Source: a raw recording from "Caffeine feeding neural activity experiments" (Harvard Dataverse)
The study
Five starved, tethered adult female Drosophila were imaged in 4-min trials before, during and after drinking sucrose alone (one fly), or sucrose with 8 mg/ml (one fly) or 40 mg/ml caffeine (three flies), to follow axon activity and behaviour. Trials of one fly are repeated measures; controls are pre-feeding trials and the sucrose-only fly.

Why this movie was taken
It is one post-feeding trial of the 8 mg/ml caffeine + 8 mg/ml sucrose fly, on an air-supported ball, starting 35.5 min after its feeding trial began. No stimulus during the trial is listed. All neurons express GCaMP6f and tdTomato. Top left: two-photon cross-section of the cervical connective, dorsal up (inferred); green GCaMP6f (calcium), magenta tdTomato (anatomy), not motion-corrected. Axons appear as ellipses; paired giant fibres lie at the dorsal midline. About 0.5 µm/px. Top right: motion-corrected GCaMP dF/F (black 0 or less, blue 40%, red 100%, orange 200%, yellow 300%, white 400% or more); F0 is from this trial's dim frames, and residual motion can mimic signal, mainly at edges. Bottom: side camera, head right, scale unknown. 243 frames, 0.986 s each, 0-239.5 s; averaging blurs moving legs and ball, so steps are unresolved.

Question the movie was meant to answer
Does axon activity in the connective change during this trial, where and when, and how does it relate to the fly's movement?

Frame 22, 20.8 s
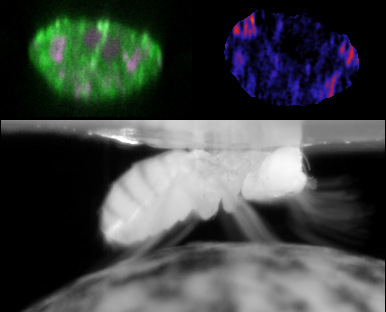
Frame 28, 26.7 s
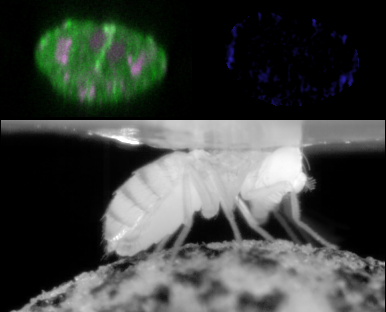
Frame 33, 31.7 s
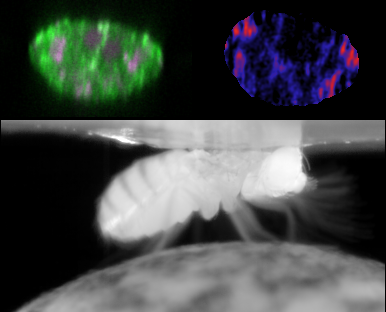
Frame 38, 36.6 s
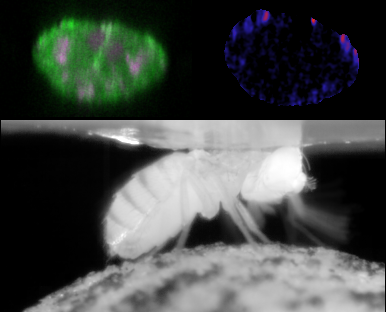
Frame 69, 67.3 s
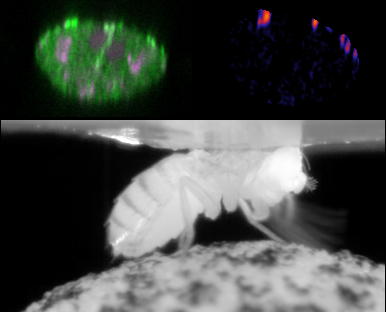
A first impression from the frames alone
The 'walking' axons may split into two ball-driving modes: a central spot with forelegs down, and rim groups with forelegs sweeping ahead. Seen: the central spot is clear in moving frames where the forelegs work under or near the head (47.5, 54.4, 157.4, 170.2, 183.1, 184.1, 191.0, 212.8 s). It is weak or absent in equally vigorous frames where the forelegs sweep widely ahead and the abdomen is straighter or lifted (20.8, 31.7, 75.2, 81.2, 143.5, 204.9, 232.6 s), although broad rim groups are strong there. At 29.7-31.7 s the spot fades within one bout as the rim groups grow. Inference: the notes treat these as one walking set, with the central spot leading. Instead the spot could report one kind of stepping or foreleg loading, and the rim groups another drive such as backward walking, turning or reaching. This may also explain why the spot looked like an onset signal in some bouts but not others. Overlap exists, for example at 74.2 s, and in the dorsolateral spot at 212.8 s.

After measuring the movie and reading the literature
Central nerve-cord spot fades when forelegs sweep forward
In one fly running on a ball, whenever the edge of its neck nerve bundle was active, a small spot near the middle was bright with the front legs working under the head (32 frames) and dim when they swept out in front (31 frames); one other fly showed a similar pattern, and the cause is not known.

Three tests are missing: out-of-plane motion cannot be seen, ball rotation sign cannot be recovered, and legs were scored by brightness, not blind by eye. The cause therefore stays open.

The observation holds in a narrower form than claimed. In frames that are vigorous and have the rim active, the midline spot was 0.46 (median) with forelegs down (32 frames) and 0.12 with forelegs sweeping (31 frames), 15 episodes each. Pairs matched for connective displacement and ball blur were lower in sweep 30 of 30 times; 20 of 20 with time since onset added. On entering sweep the spot fell in 12 of 13 transitions and on return rose in 6 of 7, so it is not merely an onset signal, though it leads the rim by about a frame.

Two exclusive modes are not supported. The rim is on in both. A further 42 vigorous foreleg-down frames, with the abdomen curled and more hind-leg blur, have neither signal. Across all moving frames without correcting for displacement there is no link (0.01), and under a looser activity rule it is only -0.26, within the null.

Could imaging or averaging make it? Each frame averages 16 scans, which hides steps and mixes behaviours within a second; this blurs states but is unlikely to separate matched frames. The dF/F display clips at zero. Movement is the serious concern: spot and rim follow sideways displacement. Raw green at the spot halves while tdTomato falls only from 86.4 to 83.5, its local contrast by about 12%, and a nearby search does not recover the signal. That favours a calcium change without proving it.

One other fly, given sucrose only, has a midline spot with the same sign (r -0.71, null maximum 0.47; partial r -0.61), so caffeine is not required for the similar pattern. But this used the looser rule, one neighbouring spot moves the opposite way, the raw signal is weak, and its foreleg-down, low-rim frames keep some spot (0.15, 10 frames). Two flies, one trial each, is the whole sample.

What the spot codes is untested. It is one-sided in the main fly and ball-blur anisotropy differs on one flank (p 0.009, uncorrected), so turning is a live option, as are pushing, backward walking and abdomen posture.

The source paper passages read do not report this. Nearest is Aymanns 2022 (PMC9605690), with walking sub-states and turn clusters among descending axons. What is left as new is a midline spot that dims with foreleg sweeping while the rim persists: a new case of a known kind.

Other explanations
A. Motion artefact, out-of-plane or deformation (about 20%). For: spot and rim correlate with lateral displacement (rho 0.63-0.84); vertical displacement differs (+0.8 v -0.5 px); in the second fly an opposite-signed pixel lies 6 px away, and an 8 px search recovers part of the signal (0.24 v 0.42). Against: matched pairs; tdTomato nearly unchanged; no recovery nearby in the main movie. Zero local red shift is weak, as the method can lock onto window edges.
B. Onset transient (about 10%). For: spot leads rim by about one frame (r 0.50 at +1, 0.46 at 0). Against: spot stays 0.25-0.31 over displacement-bout frames 1-5 and returns mid-bout.
C. Speed alone (<5%): blur 7.4 v 8.4, matched.
Within the 65% locomotor reading, not separable:
- Turning. For: the main spot is one-sided (its mirror at (107,70) does not fall with sweep, r 0.19). Ball streaks do differ in part: left-flank anisotropy 0.61 v 0.70, p 0.009, and spot v left-flank streak angle r -0.39 within down frames; angle itself does not differ at four positions (p 0.09-0.43). Uncorrected tests, no rotation sign.
- Six-leg pushing or backward walking: known connective axons; direction not recoverable.
- Abdomen posture: straighter in sweep (l120 107 v 119).
- Foreleg load or position.

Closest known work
Nearest: PMC9605690 (Aymanns 2022, opened in passages). Same: imaging in this connective, walking-related descending axons split into sub-states with spatially segregated turn clusters. Differs: brain-derived axons only; turning and speed tested; backward walking not analysed. Left as new: a midline spot that dims with foreleg sweeping while rim activity persists.
PMC10076225 (Chen 2023, opened in passages): ascending axons for walking, turning, pushing and foreleg behaviours (SS42740). Same: foreleg-linked axons. Differs: SS42740 is active across foreleg behaviours; no foreleg-position switch within walking in the passages read.
PMC6197219 (Chen 2018, opened): dMANs in six-leg pushing, MDNs before backward walking, DNa01 in turning. Possible identities, untested.
PMC12778575 (opened in passages): steering descending neurons evoke limb gestures. Same idea of separate channels; differs in behaviour and in not mapping a connective spot in the passages read.
PMC13009157 (abstract opening only): hair plates sense anterior leg limits; a lead only.

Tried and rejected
Ball direction from asymmetric correlation of static and neighbouring blurred frames gave inconsistent signs. Streak angle gave no reliable difference, but left-flank anisotropy did. Whole-map script failed on a bad mask, redone. Regression without displacement showed no spot-sweep link. Not run for lack of calls: the main movie's strict frame rule in the second fly, and blind manual scoring. Not possible: leg tracking and rotation sign from averaged video; out-of-plane motion.

